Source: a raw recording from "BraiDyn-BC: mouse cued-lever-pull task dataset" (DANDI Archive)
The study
An open collection pairing wide-field cortical calcium imaging with behavioural measurements while 25 mice learn, over 15 sessions, to pull a lever with the right forelimb within 1 s of a tone and hold it for water. Rest and sensory-stimulation recordings were also made.

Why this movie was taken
It is one excerpt of many, not chosen for its content. Awake, head-fixed, water-restricted female VGluT1-Cre::Ai162 mouse, 136 days old, training day 3. GCaMP6s in excitatory neurons reports population calcium activity, not single cells, through intact skull. Olfactory bulbs at top, visual cortex at bottom, left hemisphere on left. Left panel: blue-excited fluorescence, fixed contrast. Right panel: blue minus violet dF/F, which reduces blood-flow signals (some remain on vessels), against each pixel's 25th percentile in the clip, -3.6% (black) to +28.9% (white). 199 frames, 0-59.4 s, about 0.3 s each (9 raw frames averaged), so faster changes are blurred. No spatial scale. Tones (0.2 s): 3.9, 8.5 s (pull too short, no water); 12.8, 34.9, 56.9 s (successful). Water: 13.5, 35.1, 57.1 s. Many pulls and licks also occur between tones, e.g. pulls at 19.0-20.0, 24.6-25.3 and 37.9-38.6 s.

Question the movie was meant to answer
How, if at all, does activity across dorsal cortex relate to tones, lever pulls, licking, water and body movement early in training?

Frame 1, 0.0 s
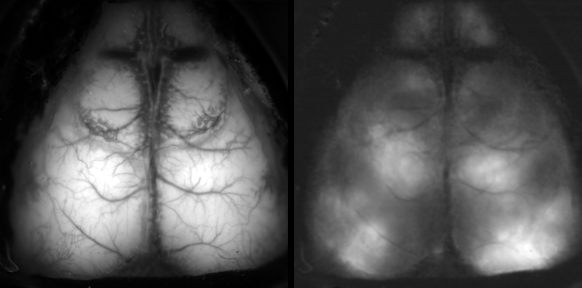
The dorsal cortex of this awake mouse lies under intact skull, both hemispheres visible from the olfactory bulbs back to visual cortex. Its glutamatergic neurons carry GCaMP6s: spiking opens voltage-gated calcium channels, calcium binds the sensor, and fluorescence rises, then decays over a second or so. Each patch therefore pools many neurons and their neuropil, mostly in upper layers. Frontal motor areas plan and drive forelimb and tongue movements, somatosensory areas receive touch and proprioception through thalamus, and visual and retrosplenial areas sit posteriorly; callosal axons and shared arousal inputs help couple the two sides. On training day 3 the tone-pull-water association is still being learned, so the experiment asks whether cortical activity follows the cue, the action, the reward or movement in general.

No tone has sounded within the clip, but the cortex is already active. Calcium is raised on both sides in parietal patches that fit limb and trunk somatosensory cortex, and in posterior-lateral visual cortex, most strongly in the right hemisphere, with a modest rise in the olfactory bulbs. Frontal motor cortex and midline retrosplenial cortex stay comparatively low. Self-generated movement with its sensory feedback could produce this pattern, as could spontaneous, arousal-linked activity, or the tail of an event just before the clip; one frame cannot separate them.

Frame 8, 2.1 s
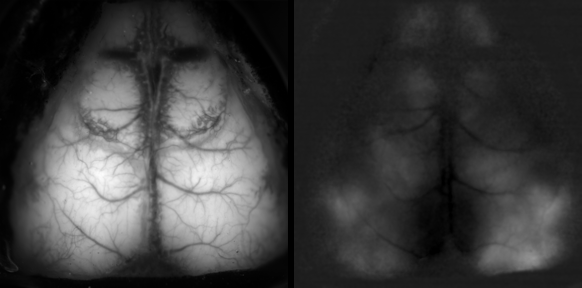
The bout of cortical activity crests and then subsides before the clip's first tone at 3.9 s, so that cue did not drive it; a tone or other event just before the recording began cannot be excluded. Calcium stays high in the somatosensory patches and climbs slightly further in visual cortex until about 0.6 s, then falls on both sides. Body movement fits this course: the load sensor averages 2.4 times the session mean over the first 2 s and 0.1 over the next 2 s, so movement with its sensory feedback probably accounts for much of the bout. A decline over roughly 1.5 s is about what GCaMP6s gives when population firing drops and neurons pump calcium out.

The areas do not quiet equally. Limb and trunk somatosensory cortex fades to a weak residue, the olfactory bulbs peak later than the cortex, near 0.9-1.2 s, before dimming, and posterior-lateral visual cortex stays most active, especially on the right. Midline retrosplenial cortex drops to its low range. Lower firing is possible there, but the sinus and veins darken too, so a delayed, incompletely corrected blood-volume rise probably contributes.

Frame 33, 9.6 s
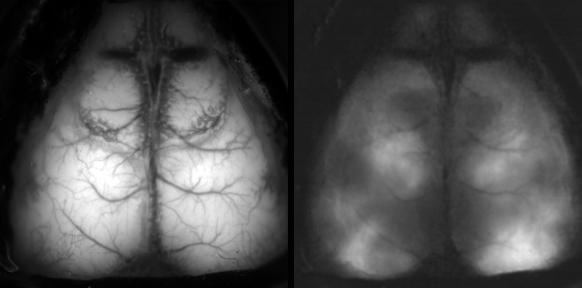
The cortex runs through two activation bouts, one around each of the first two tones, with near-silence between them. Right visual cortex starts first, at about 10% by 3.6 s, before the 3.9 s tone. Frontal, somatosensory and left visual cortex join at 4.2 s as licking begins (4.0 s), half a second before the recorded pull (4.7 s), so the cue, licking or pull preparation could start this wave but feedback from the pull could not. A second wave then builds in limb somatosensory and visual cortex and the olfactory bulbs, peaking near 5.7-6.0 s, after licking and pull have ended. The load sensor averages 2.2 times the session mean then, so body movement is its likelier partner. By 7.2 s nearly everything has fallen and the mouse is still.

Both retrosplenial cortices rise from 7.8 s, about 0.7 s before the 8.5 s tone, so sound did not start that activity; visual cortex follows while limb areas stay low. Licking from 8.7 s and the pull at 9.0 s accompany the spread to limb somatosensory and lateral frontal cortex, strong by 9.6 s, while a rounded frontal patch stays lower on each side.

Both pulls went unrewarded, so water did not drive either bout. Tone, licking and movement fall too close together to separate.

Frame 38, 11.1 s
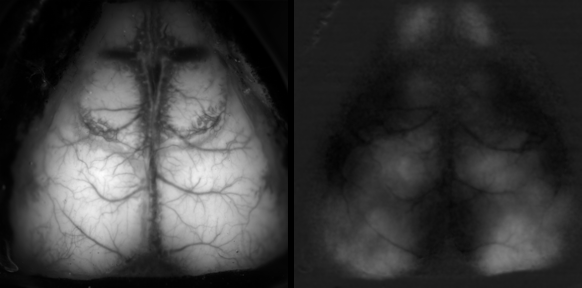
The second bout peaks and then collapses, in a staggered order. Right visual cortex peaks near 9.9-10.2 s and both limb/trunk somatosensory patches near 10.2 s, roughly 1.5 s after tone onset. That is late for a direct response to a 0.2 s sound and more like movement, sensory feedback or arousal around the failed pull: the load sensor averages 2.1 times the session mean over 8-10 s, while licking and the pull had already ended by 9.1 s. GCaMP6s lag and summation delay the peak too.

Lateral frontal cortex fades first, while a small medial frontal patch on each side brightens until about 10.2 s before dimming. By 11.1 s only weak somatosensory and visual activity remains. Frontal, lateral and retrosplenial areas are very low and the veins dark, so lower firing probably combines with residual blood-volume signal.

The olfactory bulbs run late, rising as cortex peaks and outlasting most of it, as in the earlier bouts. Their VGluT1 mitral and tufted cells could be following a change in sniffing during movement, but breathing is not recorded here.

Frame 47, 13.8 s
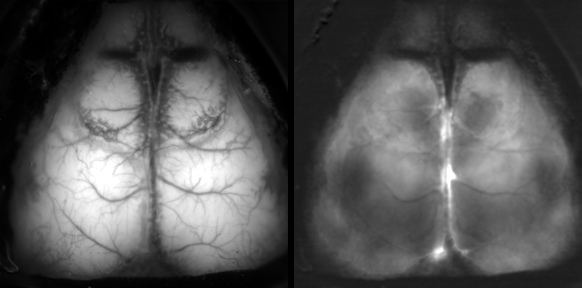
The cortex goes from near-silence to its broadest activation so far, around the first rewarded pull. A weaker bout near 12.0 s precedes the tone and involves frontal, left somatosensory and retrosplenial cortex, with no recorded lick or pull. By 12.6 s it has faded except in posterior visual cortex, and the limb somatosensory patches have become local low points, probably from reduced firing plus residual blood signal.

Just after tone onset (12.8 s) the cortex is still quiet. Lick contacts begin at 13.0 s, before the pull (13.4 s) and the water (13.5 s). By 13.2 s frontal, lateral and visual areas rise on both sides, so neither reward nor pull feedback can have started the bout; tone, early licking, pull preparation and arousal all could have. By 13.8 s calcium is much higher, and the limb patches have gone from lowest to among the brightest, a lag that fits movement feedback. The rounded frontal and far-lateral patches stay lower, and the olfactory bulbs have barely joined.

The near-symmetry suggests a licking, whole-body or arousal component beyond right-forelimb control. The midline glare sits on the sinus and probably reflects uncorrected blood signal, which changes as licking starts.

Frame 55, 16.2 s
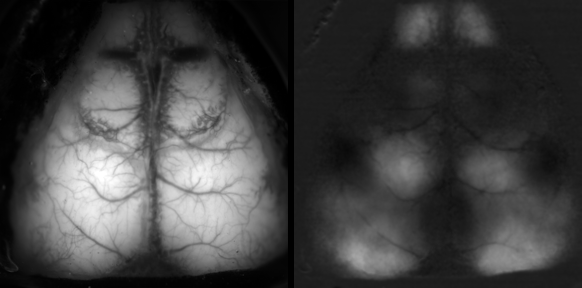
The cortex moves from near-global activation, during licking and pulling, to a few persistent regions after them. Activity stays broad through 14.4 s. Lateral frontal cortex peaks at 13.8-14.1 s and falls once the pull (to 14.0 s) and licking (to 14.3 s) end, reaching its low range by 16.2 s. Both limb/trunk somatosensory patches instead peak around 15.3-15.6 s, and posterior visual cortex climbs to its own peak at the same time. Those regions are still raised at 16.2 s, though waning.

The order suggests that the frontal response belongs to licking and pulling, while the later limb and visual wave accompanies body movement, which the load sensor puts at 2.6 times the session mean over 14-16 s. Sensory feedback, posture adjustment and arousal could all feed that wave. Water at 13.5 s arrived with licking already under way, so reward cannot be separated.

The olfactory bulbs brighten from 14.1 s to a peak of about 12% near 15.0-15.3 s, again late. Unrewarded bouts showed it too, so water is not required; sniffing during movement remains a guess.

Retrosplenial and far-lateral areas turn dark alongside the veins, so a delayed blood-volume increase probably deepens any drop in firing.

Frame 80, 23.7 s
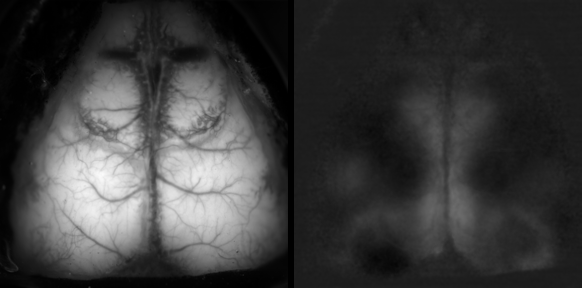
The cortex first falls quiet, then alternates between two activity patterns with no tone or water. Limb somatosensory activity is gone by 17.1 s, and visual cortex with it. Visual cortex then fires afresh at 17.4 s, about 15% on the left and 6% on the right, while the mouse is nearly still. By 18.6 s visual areas are low points too.

Licking from 18.7 s and the untoned pulls (19.0-20.0 s) bring up lateral frontal and limb somatosensory areas on both sides, from 18.9 s until about 20.1 s, with the bulbs modestly up and visual cortex low. Licking and pulling can thus engage this network without the cue. At 21.3 s a brief medial frontal and retrosplenial burst coincides with the next lick onset. The pull at 21.4-22.0 s then repeats the lateral frontal and limb pattern, strongest at 21.9 s in the right limb patch, ipsilateral to the pulling limb, and decaying by 22.5 s.

At 23.7 s retrosplenial and medial frontal cortex rise again while limb areas are low and the midline vessel is dark, so neuronal activity is credible. No lick or pull is recorded at that moment; a spontaneous or arousal-linked shift is possible, but unproven.

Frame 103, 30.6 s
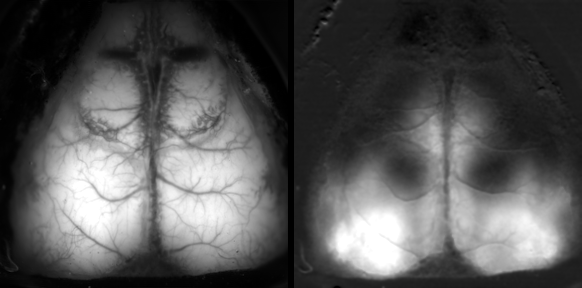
The cortex goes through two pull-type patterns and then a strong posterior-medial one, with no tone or reward nearby. During the 24.6-25.3 s pulls, with licking, lateral frontal, limb somatosensory and posterior-lateral visual areas rise together at 24.9 s. The right limb patch is brighter than the left, so contralateral control of the right forelimb cannot be the whole account. By 26.1 s cortex is quiet while the olfactory bulbs, which peaked at 25.8 s, are still raised.

At 27.0 s right visual and adjoining retrosplenial cortex activate nearly alone, with a sharp border at the midline; a purely global arousal signal would not do that. A short pull with licking (27.7-28.0 s) follows, and lateral frontal and limb areas rise at 27.9 s; the limb part fades by 28.8 s, before the frontal. By 29.4 s both visual areas are low points.

Retrosplenial and medial frontal cortex rise at 29.7 s, and by 30.6 s visual cortex is intensely active on both sides, most on the left, with retrosplenial and medial frontal cortex raised and limb patches and bulbs low. Frontal, retrosplenial and visual cortex are directly linked in mice [PMC9247711, PMC12014379], so this is probably coordinated network activity. It starts at 30.3 s, before licking and pulling begin at 30.8 s; visual input, spontaneous activity or a state change could trigger it.

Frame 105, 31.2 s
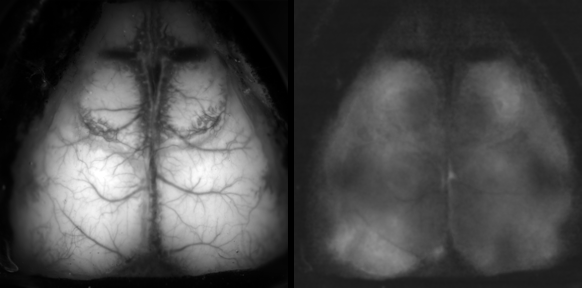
The cortex swaps its posterior-medial pattern for a frontal-lateral one within about 0.6 s, as the mouse licks (30.8-31.2 s) and pulls the lever (30.8-31.1 s) without a tone or water. Visual and retrosplenial signals fall steeply by 30.9 s, while lateral frontal cortex rises on both sides and stands out by 31.2 s at about 9%. Right visual cortex is then near its surroundings, whereas left visual cortex keeps a residue. The limb patches have climbed from lows to about 8%, and the bulbs remain low.

The new pattern resembles those during earlier uncued pulls with licking, so it most likely belongs to this action rather than to any cue. Visual and frontal-lateral networks here seem to hand over rather than share one arousal level.

Visual fluorescence drops by about half in 0.3 s, faster than GCaMP6s usually decays. The brain was displaced slightly at the 30.6 s peak, but by far too little to create a signal of that size, so the visual burst itself is probably neuronal and brief.

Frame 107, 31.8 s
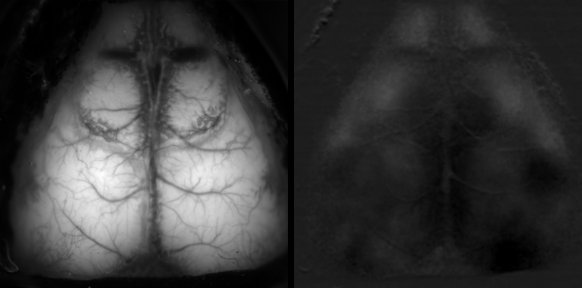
The frontal-lateral bout collapses within 0.6 s as pulling and licking stop, and the olfactory bulbs rise as it does. Lateral frontal cortex dims on both sides, from about 9% to 4%, leaving a weak band that runs back into anterior-lateral, probably face or mouth, sensorimotor cortex. The last lick contact is at 31.2 s, so this band is probably decaying calcium from the finished licking, or tongue and jaw movement that no longer reaches the spout. The bulbs rise by 31.5 s and hold, trailing the cortical bout by about half a second, as they have after earlier movements. That suits a breathing change that follows movement, though sniffing is still a guess.

The left visual residue is nearly gone by 31.8 s, and the limb patches are only faint. Right visual cortex and a right far-lateral patch become lows. Lower firing is likely; vessels now brighter than nearby tissue show that residual blood signal probably contributes to the darkest areas.

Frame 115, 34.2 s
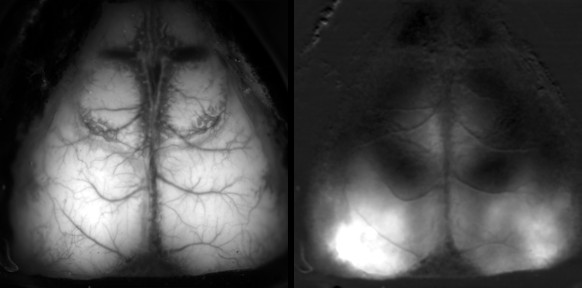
The cortex passes through near-silence and rebuilds its posterior-medial pattern before the 34.9 s tone, so neither that cue nor its reward can be the cause. No lick or pull is recorded, and the load sensor shows an almost still mouse over 32-34 s. The lateral frontal residue fades, and the olfactory bulbs fall from raised at 32.1 s to low by 32.7 s.

At 33.0 s left visual cortex activates in patches, mainly along its outer parts, perhaps higher visual areas, around a dimmer center. By 33.3 s retrosplenial and medial frontal cortex rise on both sides while right visual cortex stays low; it joins by 33.9 s as medial frontal activity weakens. This staggered recruitment suggests linked networks rather than one simultaneous arousal input, though visual input or spontaneous activity could start it.

By 34.2 s visual calcium surges, strongest on the left, with limb patches low. Relief-like edges again indicate a small displacement, but the surge is just as large in raw fluorescence and far too big to come from that, so it is probably a neuronal burst.

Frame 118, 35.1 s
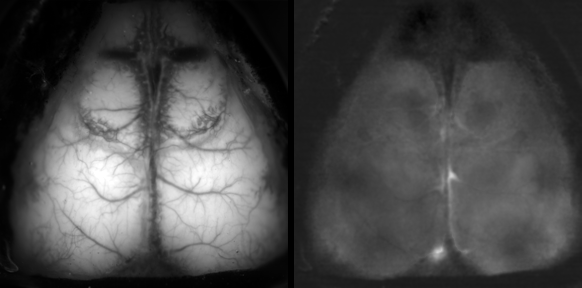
The cortex drops its posterior-medial pattern before the tone, then shifts to a broad, nearly even rise around the rewarded pull. Visual calcium falls by about half by 34.5 s and only a weak residue, mainly at the outer edges, remains by 34.8 s, so the 34.9 s cue did not end it. Raw fluorescence dims in step; the fall is fast for GCaMP6s, which suggests that the driving burst was brief.

By 35.1 s frontal, lateral and retrosplenial areas rise on both sides and the limb patches climb from lows to near their surroundings, while the rounded frontal patches stay slightly lower and the bulbs low, as at 13.2 s. Midline vessel glare points to uncorrected blood signal, which may account for part of the uniform rise. Lick contacts begin at 35.0 s and the pull and water both come at 35.1 s, only 0.1-0.2 s after tone onset, so the mouse may already have been preparing this action. Tone, licking, pull and arousal cannot be separated, and water comes too late to be the likely trigger.

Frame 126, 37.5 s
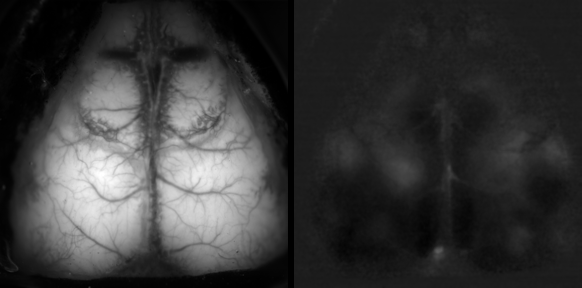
The rewarded pull's broad cortical response peaks, then narrows to the limb somatosensory areas before collapsing once the action ends. Pulling and licking last from 35.0 to 36.5 s. At 35.4 s, calcium is high across frontal and lateral cortex, with the strongest patch in lateral somatosensory cortex of the right hemisphere, ipsilateral to the pulling forelimb. By 36.0-36.3 s the right-side peak has moved medially and the left limb patch has become compact and bright. Different body parts sending feedback in turn, such as forelimb then hindlimb or trunk, could explain this shift, suggesting movement beyond the pulling limb.

Frontal cortex declines first, as after the earlier reward, but most of visual cortex stays comparatively low this time. Body movement is also smaller, under the session average rather than well above it, so sustained visual activation may follow gross movement more than reward. The bulbs rise by 36.0 s, again late, yet are nearly gone by 37.5 s while weak left-limb and bilateral far-lateral activity remains. Those far-lateral patches may be mouth or face cortex, although the last lick contact was a second earlier. Dark retrosplenial and visual areas probably combine reduced firing with residual blood signal.

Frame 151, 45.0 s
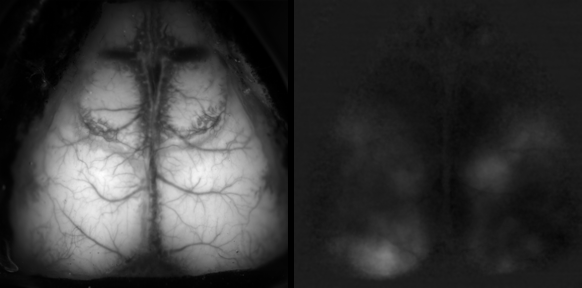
The cortex repeats its lick-and-pull pattern without a tone, then answers pulls made without licking in a different way. At the 37.9-38.6 s pulls, with licking, lateral frontal and limb somatosensory areas are high on both sides, while medial frontal and visual cortex stay low. By 39.9 s only faint retrosplenial and right-lateral activity remains. The next pull with licking, at 40.3-40.6 s, raises the same lateral frontal and limb areas at 40.5-40.8 s, fading by 41.4 s. Two more uncued repeats strengthen the link to action rather than cue.

Left visual cortex activates focally from 41.7 s while both olfactory bulbs sink to deep lows. Pulls at 42.7-43.3 and 43.6 s follow with no lick contacts. By 43.8 s the bulbs are bright, with limb, visual and posterior-lateral cortex active on both sides. Limb cortex reaches about 14%, more than in the two preceding licked pulls, but lateral frontal cortex only 2-3%, about half its level there. Lateral frontal activity thus seems tied more to licking, and limb activity to forelimb and body movement, with renewed sniffing a possible cause of the bulb rise. By 45.0 s the bulbs and most of cortex have fallen, leaving left visual and right limb cortex active, so the hemispheres decouple as the bout ends.

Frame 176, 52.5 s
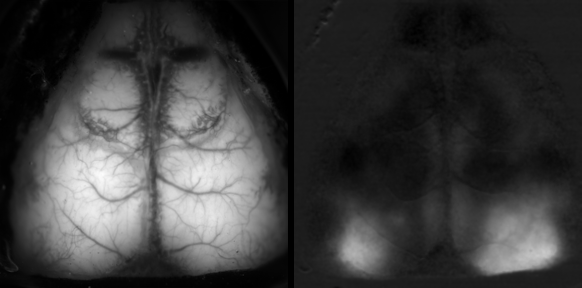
The cortex runs through four more uncued pulls, then switches to a strong visual pattern, all well before the 56.9 s tone. Pulls at 45.2 s and 46.8-47.2 s come without lick contacts: limb somatosensory areas rise each time, left visual cortex stays active, and the bulbs brighten at 46.2 s, but lateral frontal cortex barely responds. The pull at 47.8-48.5 s comes with licking, and lateral frontal cortex now joins the limb areas, at about 6% by 48.6 s, while medial frontal cortex and the bulbs stay low. This contrast again ties the frontal part to licking. Strong left visual activity alongside it shows that the visual and frontal-lateral networks can overlap.

At 50.1 s little but faint retrosplenial activity remains. A further pull at 50.3-50.8 s, with one lick contact, brings a modest frontal and limb rise at 50.7 s, and the bulbs follow at 51.0-51.3 s as the cortex fades. By 52.5 s both visual cortices surge, now more broadly on the right, so the left bias is not fixed. Retrosplenial cortex is modestly raised, with limb areas and bulbs low. The surge precedes the next lick and pull by about 0.4 s; visual input or an internal state change could trigger it.

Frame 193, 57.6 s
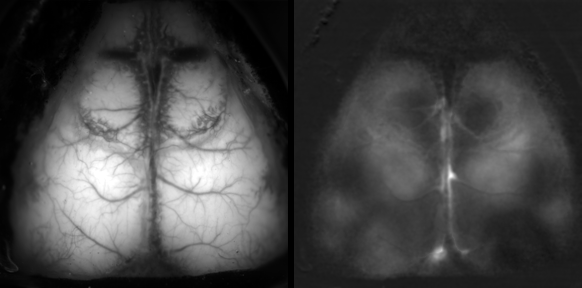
The cortex alternates networks before the tone, then repeats its rewarded-pull response. Visual calcium fades by 53.1-53.4 s as lateral frontal and limb areas rise to about 5-6% at 53.1 s, with a brief lick and pull at 52.9-53.0 s; by 54.3 s limb and visual areas are low points. Retrosplenial and posterior visual cortex then activate on both sides from 55.2 s, while limb areas and bulbs are lowest and the load sensor shows a nearly motionless mouse (0.1 over 54-56 s). By 56.7 s mainly left visual cortex persists, so the 56.9 s tone triggered none of this.

Licking starts at 57.0 s, with pull and water at 57.1 s. By 57.6 s, about 0.5 s after water, lateral frontal and limb somatosensory areas are high on both sides. The rounded frontal patches and right visual cortex stay lower, and the bulbs have not joined. This supports a shared action network of motor output, limb feedback and arousal, with tone, licking and pull still inseparable in this trial. Midline vessel glare again suggests residual blood signal.

Posterior visual activity preceded all three rewarded tones, clearly in the last two and weakly in the first, perhaps because the mouse was still, but it also occurs elsewhere, so it does not specifically signal a coming trial.

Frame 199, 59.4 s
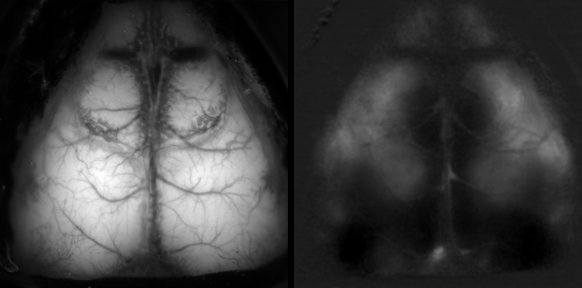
After the rewarded pull, activity in the cortex moves from limb areas to a frontal-lateral band. The limb somatosensory patches peak on both sides near 57.9-58.2 s, while the mouse pulls (57.1-58.7 s), then wane. Lateral frontal cortex, already active, climbs further from about 58.5 s together with a far-lateral, probably mouth or face, sensorimotor area, and by 59.4 s they are the most active regions, nearly symmetrically. The lick sensor argues against a simple switch from pulling to drinking: contacts stop at 58.1 s and resume only at 59.3 s, with another pull at 59.4 s. The band may reflect tongue and jaw movement that misses the spout, swallowing, or preparation of this next lick and pull; the mouth is not visible. Frontal cortex faded first after the earlier rewards, so that order is not fixed.

The olfactory bulbs again join late, peaking around 58.5-58.8 s and fading while the frontal-lateral band persists. A focal left visual response ends by 59.1-59.4 s, when both visual areas, retrosplenial and medial frontal cortex are low. Reduced firing probably combines with residual blood signal there. The clip ends with this bout unfinished, and tone, reward and movement remain inseparable.

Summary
Excitatory neurons across dorsal cortex form linked networks, and GCaMP6s reports their pooled calcium, smoothed over about a second. Bouts lasting a few seconds alternate with near-silence, and three patterns recur. Lateral frontal cortex rises on both sides with licking: 5-13% at every recorded pull with licks, but 0-2% at four pulls without them (42.7-47.2 s). Limb somatosensory cortex rises with pulls, licked or not, and together with visual cortex and the olfactory bulbs makes a slower wave when the load sensor is high (0.3, 5.7, 10.2 and 15.3 s). A posterior pattern of visual and, variably, retrosplenial and medial frontal cortex dominates at 30.6, 34.2, 52.5 and 55.5 s, usually with low limb activity; two of these (34.2, 55.5 s) came out of near-stillness. The bulbs trail cortex by about 0.6 s. Residual blood signal brightens the midline sinus at lick onset and deepens some lows; brain displacement stays near or below 0.2 pixel, too small to explain the visual peaks.

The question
The movie answers partly. Activity relates most consistently to action and body movement: the frontal-lateral and limb pattern accompanies licked pulls with or without a tone (uncued 19.8, 21.9, 24.9, 31.2, 38.7, 40.5, 48.6 s; rewarded 13.8, 35.4, 57.6 s). Lateral frontal cortex follows licks best, while limb, visual and bulb signals follow the load sensor, including grosser movement in the first 16 s. In a resting recording of the same mouse, two seconds of pulling with strong body movement and no licks raised limb and bulb signals but not lateral frontal cortex, although brief cortex-wide events there did raise it without licking. Bilateral activation shows more than right-forelimb control. No separate tone response is distinguishable: licking starts 0.1-0.2 s after each tone and rises begin with it. The activity at 0.0 s does not settle this, because failed trials here are 4.3-4.6 s apart, so a tone may have sounded just before the clip. Water did not start the first rewarded bout, which had begun by 13.2 s. With three rewarded trials, 0.3 s averaging and coarse load values, cause and learning cannot be resolved.

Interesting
1. The olfactory bulbs rise late in cortical bouts or as cortex falls (15.0, 31.5, 51.3 s) and follow body movement (correlation about 0.8 when delayed 0.6 s; a similar link appears in two other recordings of this mouse). This is a delayed partner of movement rather than an independent rhythm. Sniffing that changes with movement could drive it, since mitral/tufted responses in awake mice follow sniff timing [PMC3610170]. The lag is fairly certain, the cause is not; recording respiration, then blocking nasal airflow, would test it.

2. Posterior visual activity, sometimes with retrosplenial cortex, preceded all three rewarded tones (weakly at 12.6 s, strongly at 34.2 and 55.5 s), the last two with the mouse almost still. It could mark stillness or an internal state. It does not appear to announce action: visual and retrosplenial signals were no higher in the second before lick onsets than at shifted times. Many trials with pupil and body tracking, including darkness, would test this.

3. Visual cortex can act on one side: the right nearly alone at 27.0 s (8% against -1%), the left at 17.4 s and through most of 41.7-48.9 s. This argues against a single global arousal input. The asymmetry is fairly certain and too large for displacement; its cause is not known. Eye tracking, controlled monocular stimulation and callosal silencing could separate retinal input from local dynamics.

